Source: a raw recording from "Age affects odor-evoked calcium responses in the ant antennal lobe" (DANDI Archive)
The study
The authors image odour-evoked calcium in the antennal lobe of living clonal raider ants (Ooceraea biroi) and ask whether odour coding differs between young, nurse-like workers (about two weeks old) and older, forager-like workers (about two months old). Ants received five general odorants, two alarm pheromones or paraffin oil solvent, with odours at 3% or 48%.

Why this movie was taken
It is one of many recordings in that collection, not chosen for what it shows. An 18-day-old clonal line B female worker is given 48% 3-hexanone, a general odorant, triggered from 2.4 to 7.4 s. GCaMP6s is in Orco-positive olfactory sensory neurons and reports calcium in their axons in the glomeruli. Right antennal lobe; up is lateral, right anterior, though the picture may be rotated or mirrored. Top row: mean of 4 planes 25-70 µm deep; bottom: 4 planes 85-130 µm deep. Left: fluorescence. Right: dF/F against the first 3 volumes (dark grey no change, brighter a rise, black a fall). 40 volumes, 1.21 s apart, 0 to 47.18 s; 0.385 µm per pixel. Only 8 of 33 planes are used, so other glomeruli are missed. Planes are aligned in x and y only; depth shifts can cause flicker or mottling, and bleaching is uncorrected.

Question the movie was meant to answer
Does calcium in the sensory axons change around the odour pulse, and if so where, when and for how long?

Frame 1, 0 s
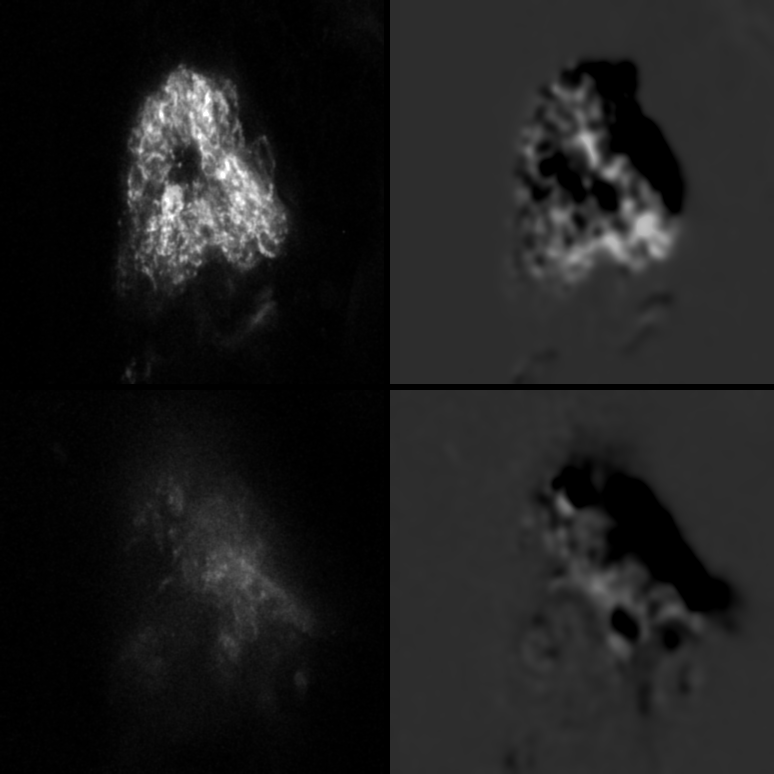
The axon terminals of Orco-positive olfactory sensory neurons fill this ant's right antennal lobe. Their cell bodies sit in the antenna, where each neuron's odorant receptor pairs with the co-receptor Orco to form an odour-gated cation channel. In insects generally, neurons sharing a receptor converge on the same glomerulus, and clonal raider ants have about 500 glomeruli. Spikes arriving there open calcium channels and drive transmitter release onto projection neurons and local interneurons, so GCaMP6s reports the lobe's input. The experiment will ask which glomeruli 3-hexanone recruits, and for how long.

No odour has been given yet, and resting GCaMP6s already outlines a dense cluster of axon-wrapped, rounded compartments in the shallower planes, around a darker core that probably holds few labelled axons. The deeper axons look dim and blurred, probably through light scattering and sparser labelling there.

The strong dF/F pattern is unlikely to be neural activity: a broad fall along one flank at both depths, beside mottled rises, suggests that the brain shifted within the three baseline volumes. Spontaneous firing could hide within this, but the frame cannot show it, and the mixed baseline may distort later dF/F along that edge.

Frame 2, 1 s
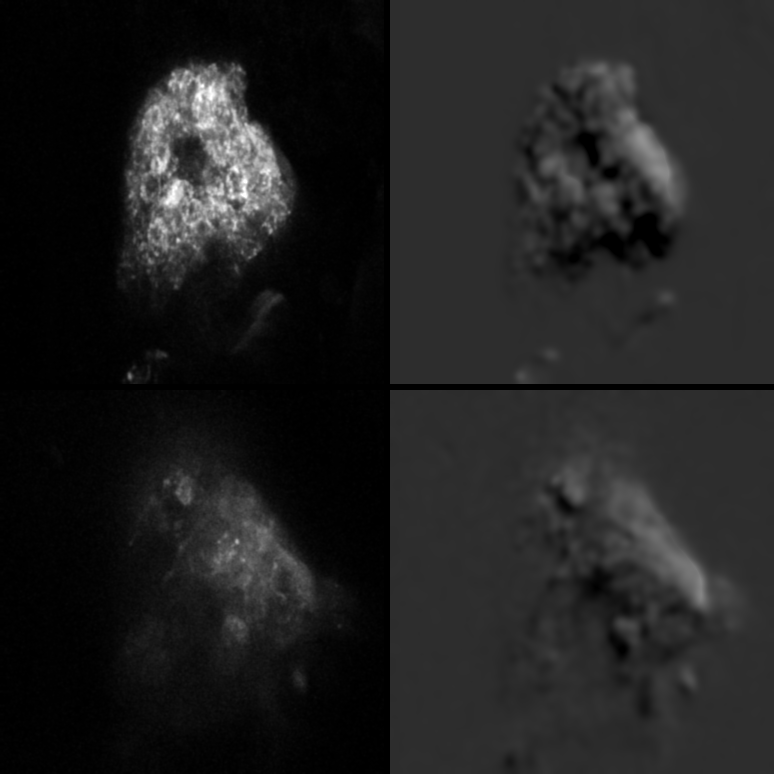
The whole antennal lobe has moved, probably in depth, and the sensory axons show no convincing calcium change; the odour is still six seconds from its trigger's far end and over a second from its start. The axon-wrapped compartments appear as a different cross-section: the lobe's outline has filled out along the flank that was missing, the poorly labelled core is larger and rounder, and separate glomerulus-like rings have come into view. The deeper axons have sharpened too, so some of the blur I put down to scattering and sparse labelling was displacement.

The dF/F pattern has reversed, with the dark flank now raised at both depths and the raised shallow border opposite the apex now fallen. Axons firing in selected glomeruli would not redraw the lobe's edge or its unlabelled core. Part of the reversal is arithmetic, because both volumes belong to the three-volume baseline. The cause is probably body movement, such as gut or head muscle contraction or haemolymph pumping, none of which is visible here. Resting activity cannot be separated from it.

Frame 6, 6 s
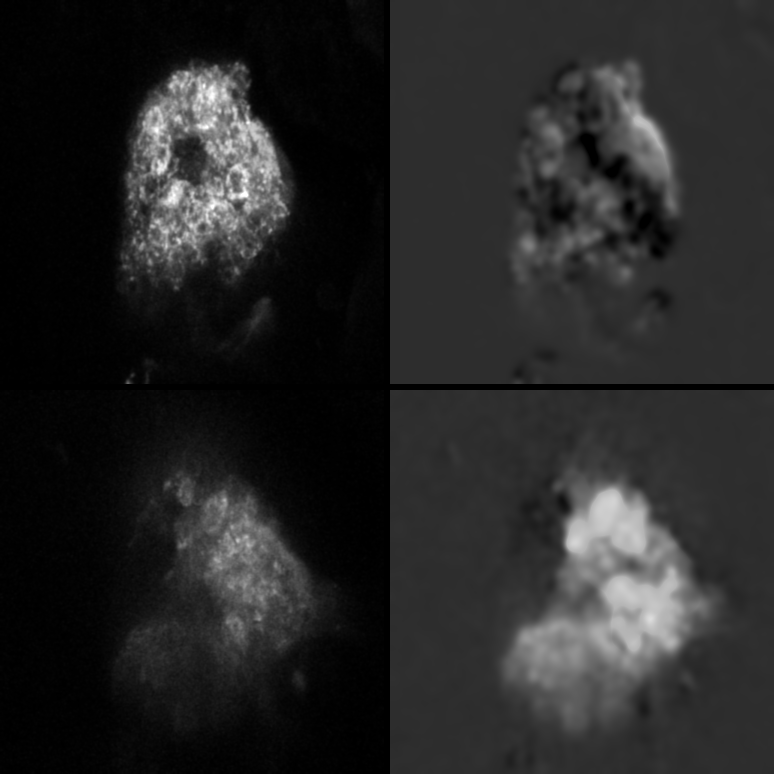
The odour has reached the antenna, and sensory axons in the deeper antennal lobe are responding with a strong calcium rise. At about 3.6 s, over a second after the trigger, there was only motion mottling. By 4.8 s several rounded, glomerulus-like domains near the apex and a second group farther down had brightened by about a third, and a more diffuse lobe beside the second group had begun to rise faintly with them. By 6 s all three are stronger; the diffuse lobe, dim at rest, has doubled. The lag probably combines odour travel through the tubing with GCaMP6s's slow rise. Receptors that bind 3-hexanone presumably open their Orco channels, and the spikes let calcium into the terminals; at 48%, weakly tuned receptors may be recruited too.

Displacement alone is unlikely, because fluorescence itself rises in these domains while the shallow pattern largely keeps its earlier motion signature. Small shallow rises remain ambiguous. The dim deep baseline inflates dF/F, and low resting calcium, not just scattering or sparse labelling, may explain that dimness.

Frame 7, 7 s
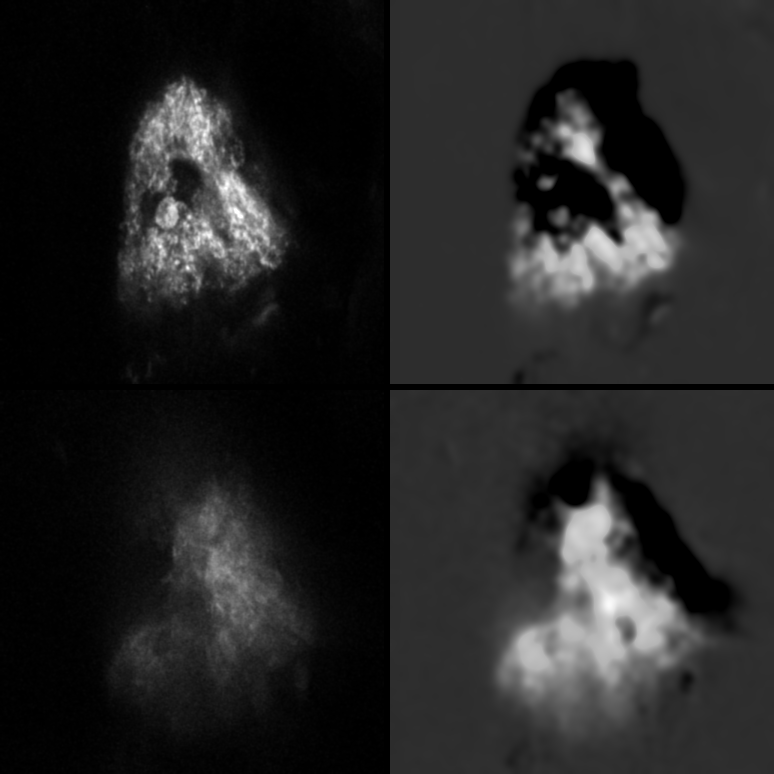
The brain has moved abruptly, probably in depth, while the odour valve is still open, so the sensory axons' calcium is now hard to read. The shallow lobe has lost its flank and narrowed toward the apex, and a separate bright glomerulus has appeared beside the poorly labelled core. Axons falling silent would dim in place rather than redraw the tissue, so the broad dF/F fall along the same flank at both depths is not inhibition. The raised border opposite the apex is equally suspect: this pairing of lost flank and raised border matches the opening volume, before any odour.

Deep axons probably still carry odour-driven calcium, since dF/F stays high near the apex and farther down. But the separate domains have merged and their fluorescence is blurred, so the apparent spread cannot be taken as new glomeruli being recruited. Muscle contraction probably moved the brain; the odour may have provoked it, but the similar pre-odour shift shows that it need not have.

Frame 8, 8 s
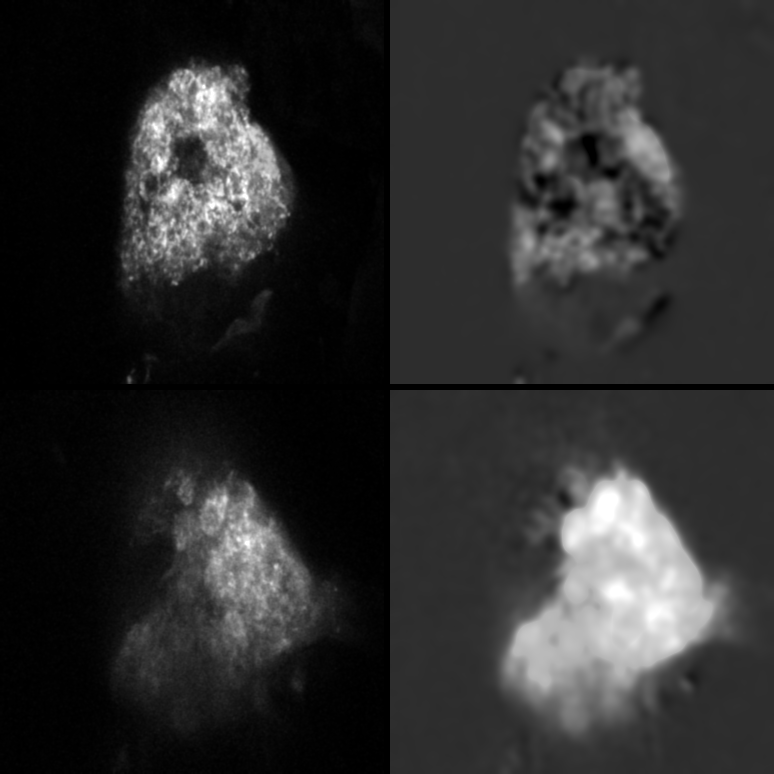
Sensory axons deep in the lobe hold even more calcium than at 6 s, about a second after the valve closed, and the brain has moved back toward its earlier position. The shallow lobe has regained its flank and rounded outline, and the fall along that flank has vanished at both depths, supporting displacement over inhibition.

The deeper fluorescence is brighter and sharper, with rounded glomeruli distinct near the apex. dF/F peaks there and in patches farther down, in much the same regions as the 6 s response, so these are the best candidates for odour-driven input. Lingering odour, continued receptor firing and GCaMP6s's slow decay could each sustain it.

The broad deep rise does not mean that every glomerulus was recruited: one ring-shaped glomerulus beside the apex, already clear before the odour, brightens by only about a tenth. Brighter tissue shifting into these planes and a low, mixed baseline could also raise dF/F broadly. The shallow axons are now starting to brighten as well, by roughly 10 to 15% over more than half of the lobe and most along the border opposite the apex. That could be a weaker odour response, but it follows directly on the jolt, so it is still tentative.

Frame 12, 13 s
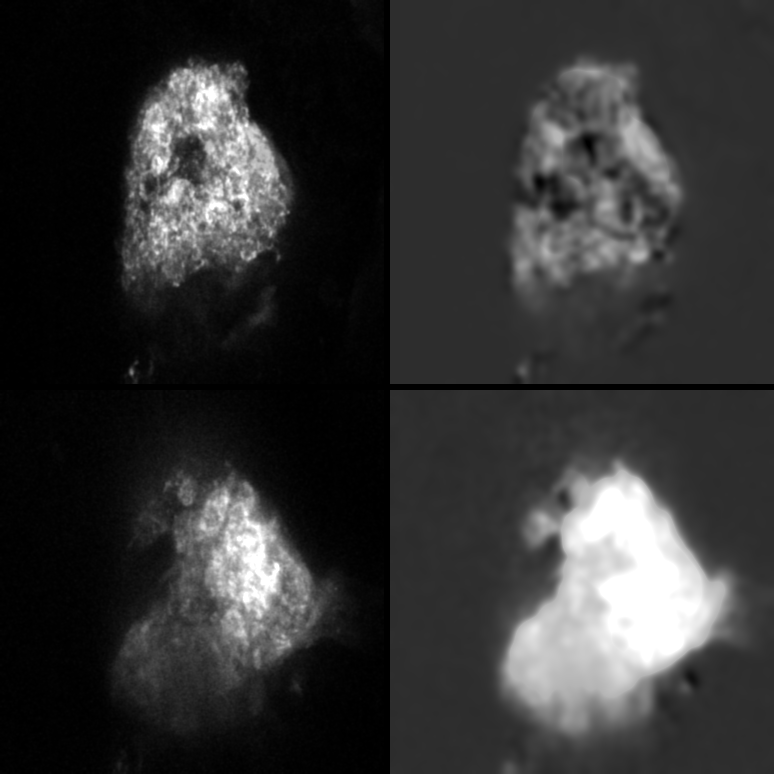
Deep in the lobe, the sensory axons' signal grows rather than decays, nearly 6 s after the odour valve closed. GCaMP6s's slow decay alone, one of my 8 s explanations, cannot account for this. The signal barely rises by about 10 s, then climbs. The high dF/F patches near the apex and farther down join into one band along the flank, where fluorescence itself also brightens to three to four times its pre-odour level.

Odour lingering around the antenna could keep Orco channels open and the axons firing, adding calcium to these terminals. Movement contributes: a narrow fall along the flank at both depths appears at about 10 s and vanishes in the next volume, too brief and edge-bound for inhibition, and the changing glomerular rings suggest slow depth drift. But other recordings of 48% 3-hexanone, one in this same ant without such jolts, also keep rising after the valve closes, so most of the growth is probably calcium.

The growing band does not prove that more glomeruli were recruited. The shallow axons now brighten too, by about a quarter across nearly the whole lobe compared with the pre-odour volume at 1 s, which shows much the same cross-section. Motion makes scattered rises and falls, so this even rise is probably a weaker odour response.

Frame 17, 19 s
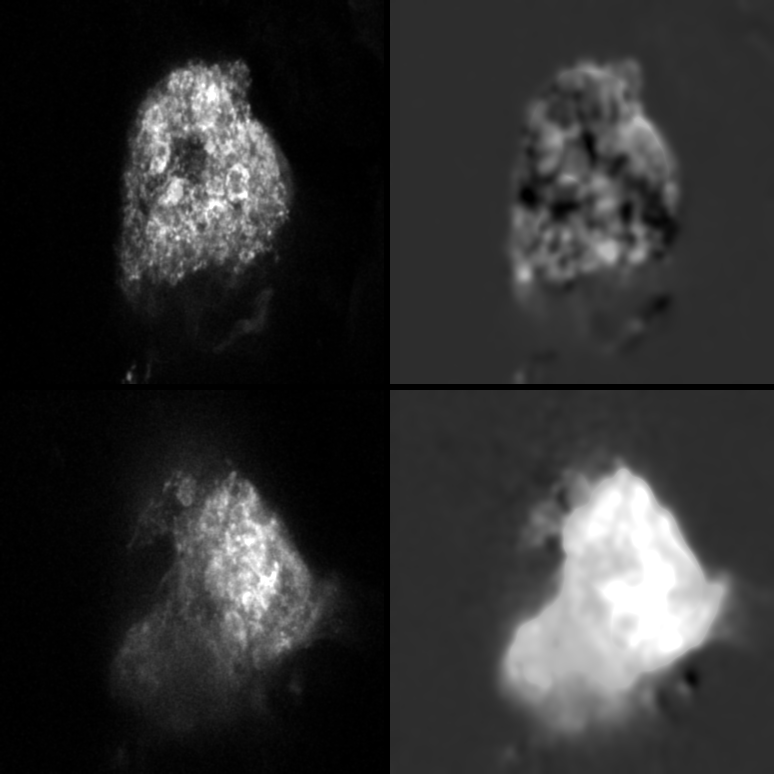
The deep sensory axons' signal has passed its peak and is slowly declining, about 12 s after the odour valve closed, though dF/F remains high. The continuous band seen at 13 s thins and breaks up over several volumes: the apex fades more, while the second group farther down stays strongest, and fluorescence itself dims. Receptors are probably firing less as 3-hexanone clears, letting pumps and exchangers remove calcium from the terminals faster than it enters. The slow fall suggests that odour or receptor activity persists beyond the pulse, since GCaMP6s usually decays within a few seconds.

Depth drift still limits this reading. The rings near the deep apex lose their definition, while a glomerular ring sharpens beside the shallow core without a matching uniform dF/F rise. The apex's greater loss may therefore be partly displacement, and bleaching may add to the overall decline.

The shallow axons follow the same course: their lobe-wide rise holds near a fifth to a quarter until about 16 s and has eased to about 16% now. The border opposite the apex, where the relative rise is largest, also peaks at 15 to 16 s. This parallel supports a weak shallow response, although drift clearly shapes its mottling.

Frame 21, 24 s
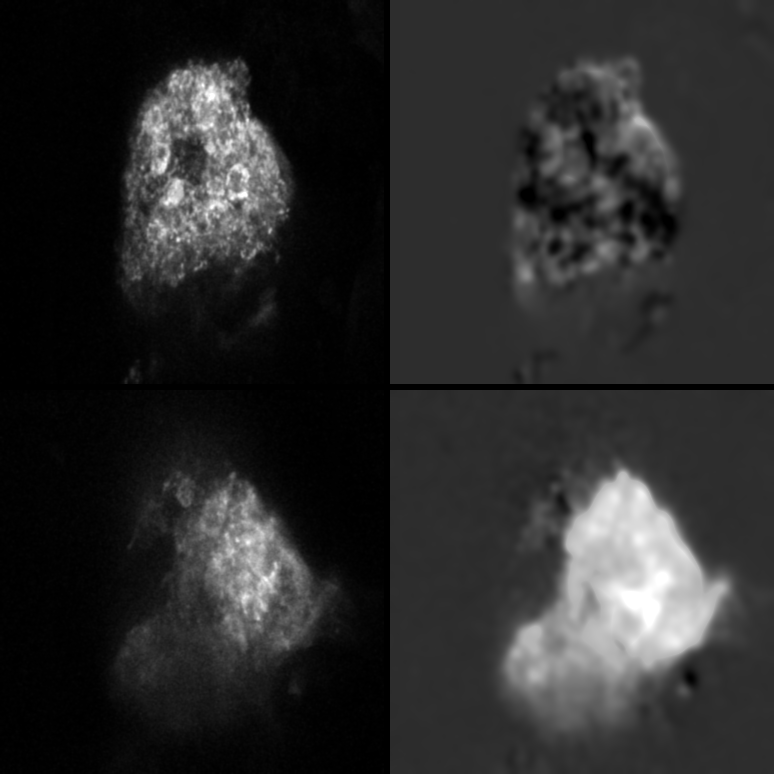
Calcium in the deep sensory axons keeps draining, yet about 17 s after the odour valve closed it remains well above baseline, at roughly half its peak rise. The decline is uneven: near the apex the merged signal shrinks to a few small glomerulus-like spots, while the middle of the second group stays strongest. Those axons may belong to receptors that 3-hexanone drives harder or leaves more slowly, though their higher peak alone would also keep them elevated longest, and the saturated dF/F display may hide some of their decline. Deep fluorescence also dims, but uniform bleaching would not produce this regional pattern.

The diffuse lobe fades too, and between 23 and 24 s gaps open along its junction with the main lobe. That step is abrupt enough to suggest some displacement.

The shallow rise is fading as well, to about 5% above the pre-odour level. The border opposite the apex drops sharply by 22 s, as the faint neighbouring structure changes shape, so movement sets that step even if calcium is also leaving. The scattered shallow falls that deepen now are mostly the end of this rise seen against a mixed baseline, with drift and bleaching added, rather than inhibition.

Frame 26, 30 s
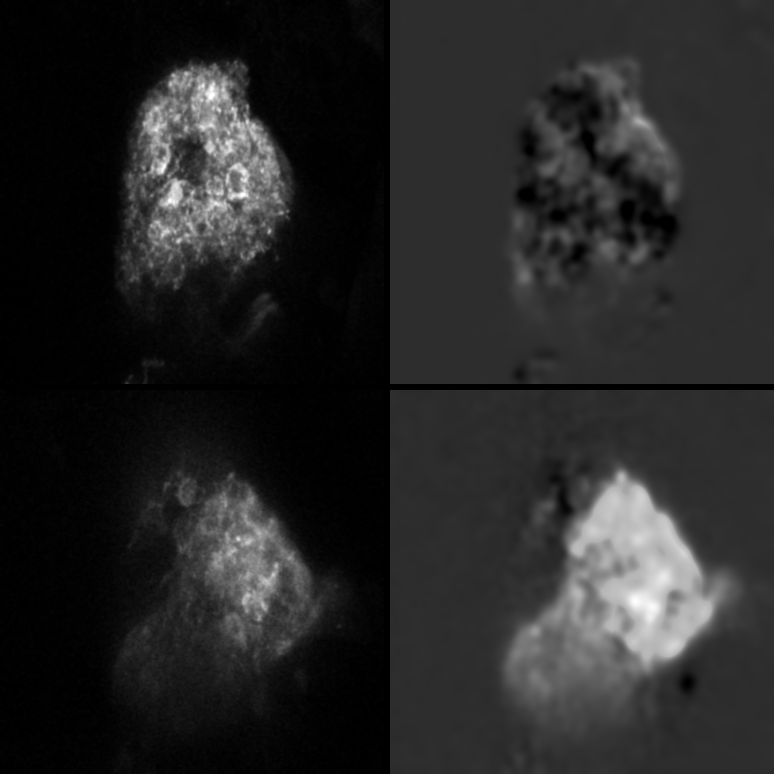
Calcium in the deep sensory axons keeps falling, yet most of the deep lobe is still well above baseline about 23 s after the odour valve closed. The middle of the second group remains strongest but shrinks, and the diffuse lobe fades further. Spiking has probably dropped enough for calcium removal to outpace entry, though residual odour or slowly recovering receptors may still sustain some input.

The loss becomes patchy. The gaps first seen at 24 s persist and spread along the flank next to the diffuse lobe, and by 30 s small ones also open on the opposite flank. Because they persist, a brief jolt alone cannot explain them, but slow drift could: as the response wanes, mismatch with the baseline shows through, so each gap need not be a glomerulus falling silent. At 29 s a ring and a bright edge spot appear and then vanish, beside changes outside the lobe, so they are probably movement rather than renewed firing.

The shallow axons are back at about their pre-odour fluorescence, so their weaker rise has ended well before the deep one. What remains there is motion-like mottling, with falls that drift and bleaching could explain.

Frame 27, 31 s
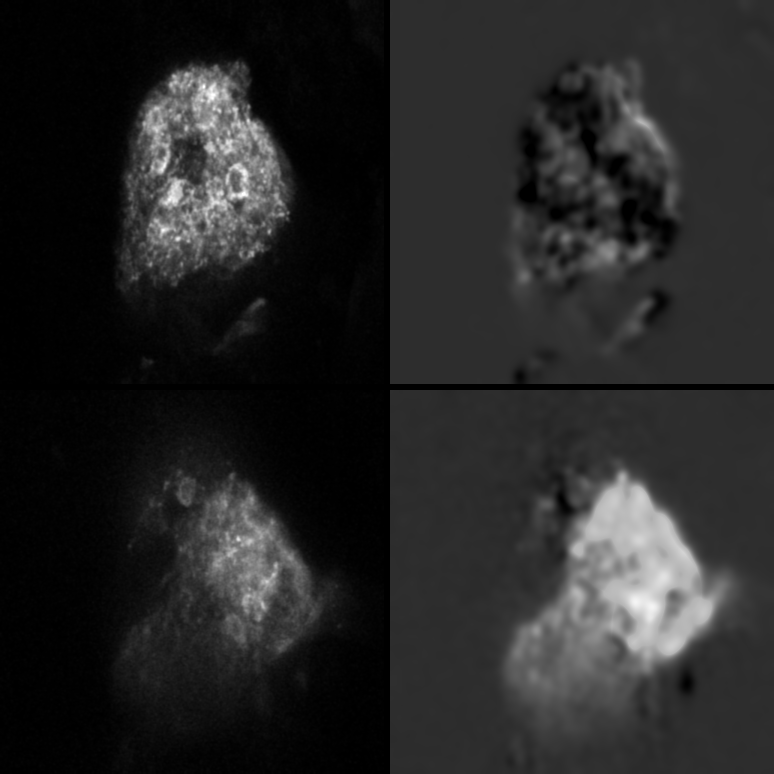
The tissue around the antennal lobe shifts within this one volume, while calcium in the deep sensory axons stays high about 24 s after the odour valve closed. The faint elongated structure beside the shallow lobe, perhaps a nerve or trachea, changes position and shape, leaving a dF/F rise directly alongside a fall. That pairing is what displacement produces. The poorly labelled core and neighbouring glomerular rings barely move, so the shift is probably uneven or in depth. The thin rim that sharpens along the shallow flank, and the small patches rising at the border opposite the apex, are therefore poor evidence of renewed input.

In the deep lobe, the middle of the second group remains strongest and the diffuse lobe changes little. The small gaps on the flank opposite the diffuse lobe and at its junction widen slightly in the same step, which favours displacement over particular glomeruli falling silent, although slow calcium clearance probably continues underneath.

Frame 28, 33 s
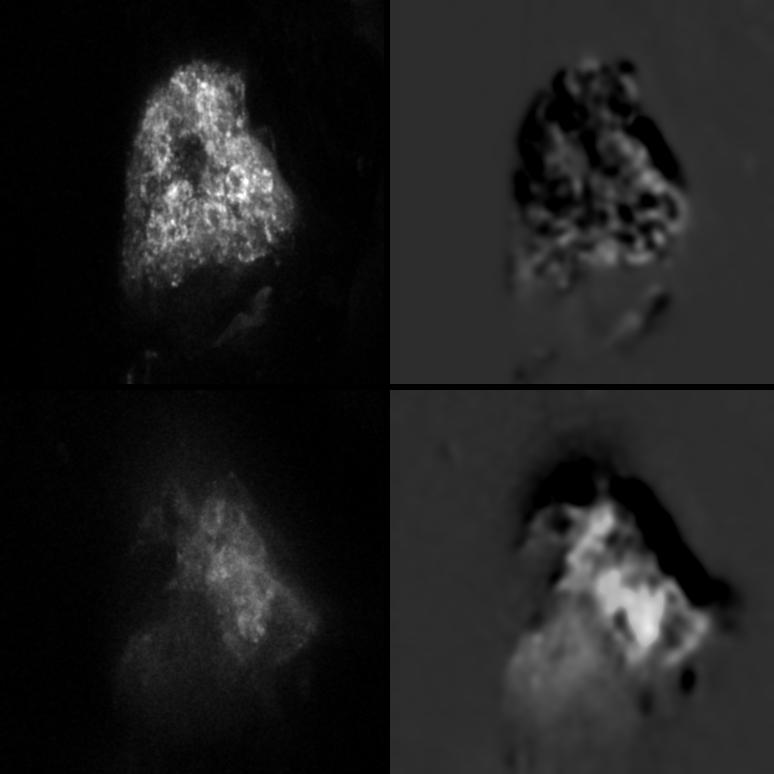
The brain jolts again, probably in depth, about 25 s after the odour valve closed, so this sudden loss of deep dF/F is mostly not calcium leaving the axons. Within one volume, fluorescence along the deep apex and flank disappears and dF/F there swings from strongly raised to below baseline. The shallow lobe loses the same flank, its rim flips from a rise to a fall, and different glomerular rings come into view. GCaMP6s decay would dim axons in place, and inhibition would not redraw the lobe's edge at both depths.

The middle of the second deep group stays strongly raised although the surrounding tissue dims. Its axons probably still hold odour-evoked calcium, though brighter tissue moving into these planes could contribute. The diffuse lobe remains modestly raised.

The lost flank resembles those at 0 and 7 s. Recurrence long after the pulse makes spontaneous body movement, perhaps muscle contraction, more likely than an odour-triggered reaction.

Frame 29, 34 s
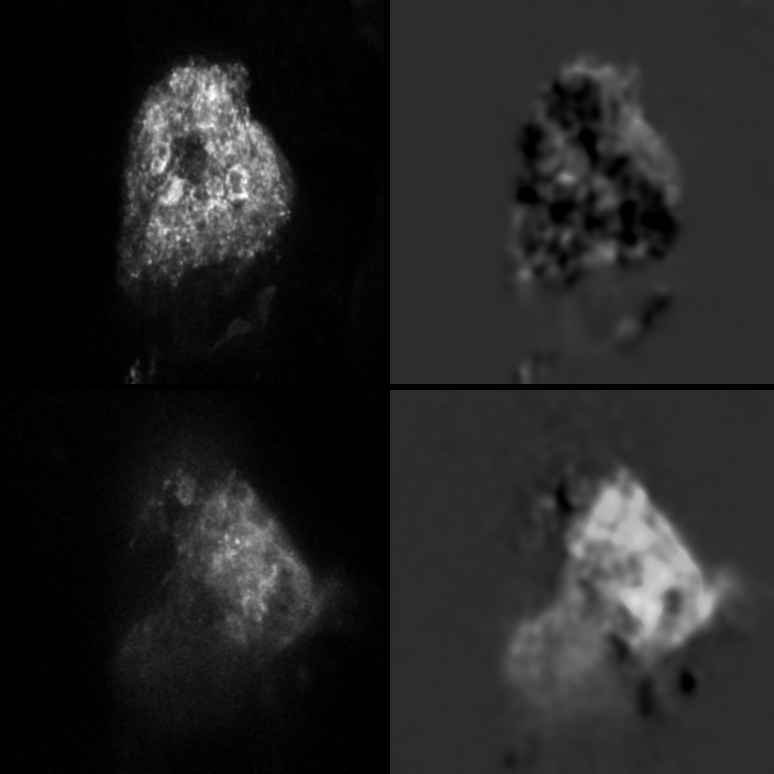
The brain springs back within one volume, about 27 s after the odour valve closed, and the deep sensory axons turn out still to hold raised calcium. The deep flank and apex regain their fluorescence and swing from below baseline to strongly raised dF/F, while the shallow lobe recovers its flank and the rings beside its poorly labelled core. So rapid a reversal at both depths confirms that the 33 s loss was displacement; a fresh burst of firing would not restore the lobe's outline.

The return is not exact. The apex, flank and second group all come back dimmer than at 31 s, a larger step than the slow decline before it, and the deep section now resembles the pre-odour volumes more closely than it did at 31 s. Drift had therefore probably added to the earlier rise. Even so, the apex is still about 40% and the middle of the second group about 80% above those pre-odour volumes, so the closer match strengthens the case for lasting calcium there. The diffuse lobe also remains modestly raised. Deepened shallow falls beside the raised rim still look like mismatch and bleaching rather than inhibition.

